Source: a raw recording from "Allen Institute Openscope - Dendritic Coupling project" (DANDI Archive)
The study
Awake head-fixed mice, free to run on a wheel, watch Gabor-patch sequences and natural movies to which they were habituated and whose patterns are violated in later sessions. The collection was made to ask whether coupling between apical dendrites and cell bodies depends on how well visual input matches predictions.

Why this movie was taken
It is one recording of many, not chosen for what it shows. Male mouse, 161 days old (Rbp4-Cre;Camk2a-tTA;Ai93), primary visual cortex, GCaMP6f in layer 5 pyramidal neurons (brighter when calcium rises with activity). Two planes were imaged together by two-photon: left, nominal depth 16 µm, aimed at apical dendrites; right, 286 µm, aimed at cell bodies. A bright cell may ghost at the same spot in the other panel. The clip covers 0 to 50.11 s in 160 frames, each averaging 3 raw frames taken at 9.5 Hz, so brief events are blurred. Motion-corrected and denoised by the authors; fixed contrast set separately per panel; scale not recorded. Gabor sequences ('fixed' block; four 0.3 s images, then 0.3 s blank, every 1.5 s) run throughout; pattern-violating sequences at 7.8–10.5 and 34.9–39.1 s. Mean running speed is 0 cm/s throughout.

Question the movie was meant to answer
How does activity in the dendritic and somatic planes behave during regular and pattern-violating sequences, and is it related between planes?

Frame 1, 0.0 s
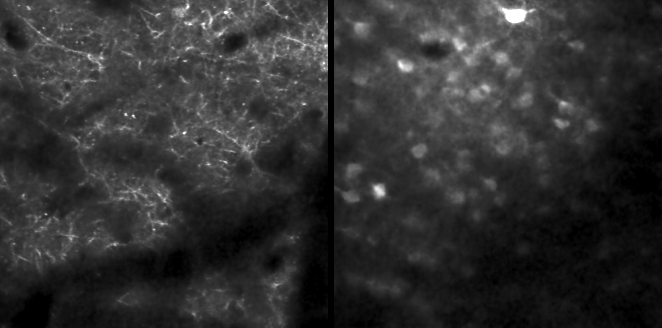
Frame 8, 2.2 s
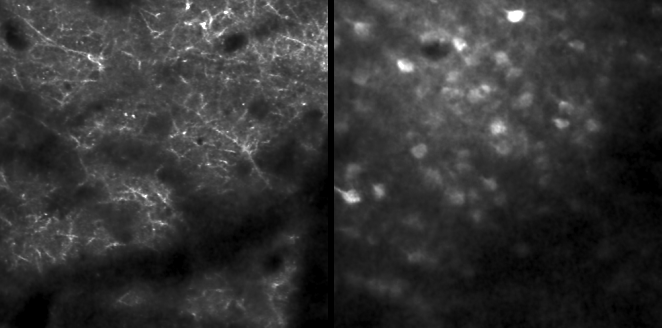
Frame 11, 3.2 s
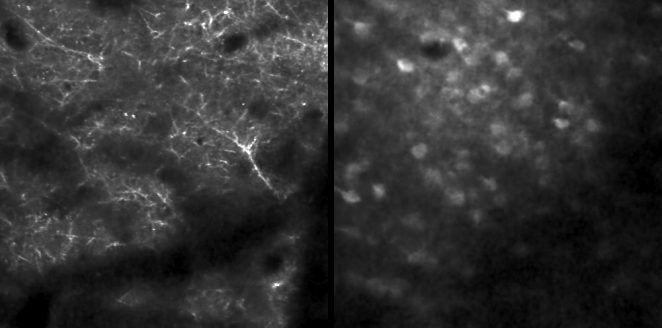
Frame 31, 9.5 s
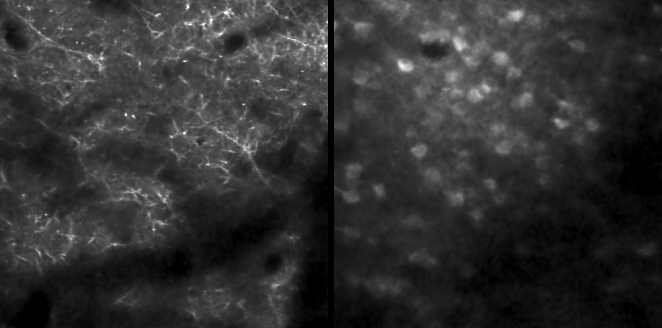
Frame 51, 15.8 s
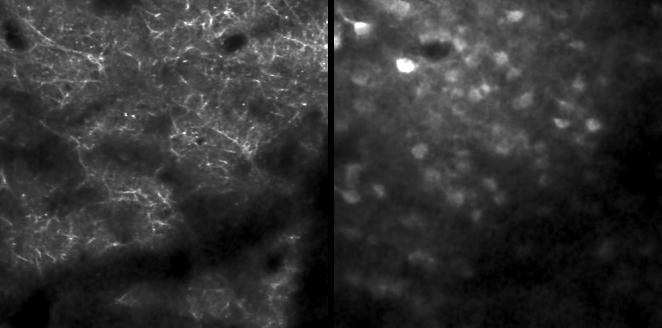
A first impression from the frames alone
One apparent tuft is recruited in different parts on different occasions, with stem and daughter nearly swapping. Seen: at 3.2 s the stem and fork dominate. At 9.8 s the long daughter leads, and per the notes the whole tuft follows by 10.7 s. At 14.2 s a thick length of daughter is bright while the stem stays dim, and a thin thread above the arbor is also bright. Known: tuft-wide calcium spikes and branch-local NMDA spikes both exist, and branch-restricted events are reported as rarer. Inference: this could be graded compartmental recruitment in one neuron, or a partial event preceding a whole-tuft event (9.8 to 10.7 s). The notes underplay a rival: two neurons' dendrites crossing at the fork. The thread lit only at 14.2 s makes that plausible.

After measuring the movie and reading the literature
A tuft seeming to swap branches: crossing neurites
A dendritic tuft in mouse visual cortex seemed to light up in different parts at different times, but at this one site the clearest "swap" is best explained by a second neurite that runs along part of the tuft and then leaves by its own path, while one of the events, lasting about 0.6 seconds, stays unexplained.

No z-stack, undenoised data or whole session was available, so cell identity stays inferred; all claims concern one site in one movie.

The reader saw a tuft beside a large vessel light in different parts. The pixels confirm it. Stem and outer daughter measure 0.28 and 0.01 at 3.2 s, 0.10 and 0.24 at 9.8 s, 0.50 and 0.07 at 10.7 s, 0.00 and 0.43 at 14.2 s, against noise of about 0.005. The daughter rises with the stem in 1 of 4 stem episodes; the stem is silent in 2 of 3 daughter episodes. Drift, focus change and crosstalk are excluded.

The 14.2 s event is probably not the tuft. Signal comes down a thin thread, runs along the daughter, shares about 6 pixels with the tuft's left limb, then leaves its axis before the fork and reappears 2-2.5 pixels to one side, while limb and stem stay near baseline. At 3.2 s the tuft's limb instead turns into a short twig. An independent test agrees: in 78 quiet frames the daughter follows the off-axis spot (r 0.58) and thread (0.35-0.42), not stem (-0.05), limb (0.00) or right arm (0.07). Two neurites overlapping in projection is the simplest reading. Against it: the whole off-axis route is clear in only 1 of 3 daughter episodes, the weak 48.8 s event supports it only partly, and the tuft's own limb and stem correlate at just 0.15 in quiet frames.

The 9.8 s event remains open. Scaled copies of the two neurites leave an inner-limb excess in 2 frames (+0.105, +0.079; control medians -0.04 to +0.04, single fits up to 0.14 when saturated) and over-predict the off-axis spot. A third process, template or denoiser error, or a local limb event could each do this. Other tufts light at the same moment, so co-lighting does not show one cell.

Any "partial precedes whole" claim meets another trap. In 5 of 5 movies isolated events sit on a pedestal about 10 displayed (30 raw) frames either side of the peak; a denoiser using neighbouring frames is the likely, inferred, cause. The faint stem at 9.8 s lies within its range.

The motif was flagged automatically in 2 of 4 other movies, both this mouse, and in neither other mouse, so no generality is claimed. That labelled neighbours can mimic local events is stated for V1 layer 5 in PMC6974354, and that apical segments intersect in PMC10192216. No paper for this dataset was found. What is left is one worked example of a known confound, with one unresolved 0.6 s residual.

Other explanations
(1) Graded compartmental recruitment in one neuron. For: stem-only and D-only events both exist; at 9.8 s signal falls from limb and fork to stem. Against: at 14.2 s the light leaves the tuft's axis before the fork; D's quiet-frame activity follows the thread and spot, not stem or limb. About 0.1 for 14.2 s. A variant, B as a recurrent branch of the same cell that meets the stem out of plane, is not excluded (about 0.1).
(2) Partial event preceding a whole-tuft event (9.8 to 10.7 s). For: limb excess, limb-to-stem ratio 2.87 and 2.56 at f32-f33 against 0.58-1.65 in the 14 other frames with stem signal. Against: stem at f32 is 20% of its f35 peak, inside the 2.5-24% pedestal range, so part of it may be a shadow of 10.7 s, and this alone can distort that ratio; D is not part of the 10.7 s event. About 0.2.
(3) Focus or drift: at most 0.1 px, stable correlation, neighbours a few px apart changing oppositely. Below 0.03.
(4) Somatic-plane crosstalk: none at these pixels. Below 0.02.
(5) Population synchrony: another tuft piece, a distant strand and the top-left dendrite also light at 9.8 s, so co-lighting does not prove one cell; this weakens (2).
(6) Processing. Overlap itself can be made by projection: the optical section has thickness and each panel was shrunk 496 to 328 px. Averaging 3 raw frames can merge sequential events at f32-f33. The denoiser can spread or shift weak signal in time. None readily creates a second path 2.5 px off-axis with the stem at zero; all could contribute to the 9.8 s residual.
Cell bodies do not decide it: no soma-plane pixel tracks stem (best r 0.53) or D (0.49), though the same search finds r 0.97 for the separate tuft piece.

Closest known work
Nearest: PMC6974354 (opened; V1 layer 5, awake mouse). Same: tuft events in this cell class; states that contamination from other labelled neurons' axons or dendrites "may lead to local signals detected in single dendrites", and excludes overlapping ROIs after 3D reconstruction. Less than 3% of transients were branch-specific, mostly the smallest. Differs: sparse labelling with z-stacks. Left as new here: only one worked example, without a stack, and the denoiser pedestal as a further trap (I did not search exhaustively for the pedestal; one search, a check, gave titles only).
PMC10192216 (opened): acknowledges intersecting dendrites but leans toward independent segments; no single-site test in the passages read.
PMC10860604 (opened): cites task events compartmentalised within about 10 um; no crossing test in the passages read.
PMC6821494 (abstract opening only): most dendritic transients coincide with global events; nearest for the unexplained 9.8 s limb excess.
PMC10515957 and PMC12121936 (abstracts only): demixing and ROI-grouping tools for this kind of problem.

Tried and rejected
Focus, drift, repeated frames, crosstalk: rejected. A first NNLS of f32 and f33 on A, B and the neighbouring tuft piece explained about 70% and left limb residuals; repeated with up to 12 template pairs, saturated pixels removed and control frames, the limb excess stayed but the fork excess proved non-specific, also positive at f34-f37 and f104. Matching somata to stem or D failed. Re-finding the tuft on other days failed. The crossing motif was not found in the two other mice. The weak 48.8 s D event was tested as a second case of B and is only partly consistent: spot and lower thread up 0.02, knot not. The stem value at 9.8 s was first read as real attenuation; the pedestal makes that unsafe.

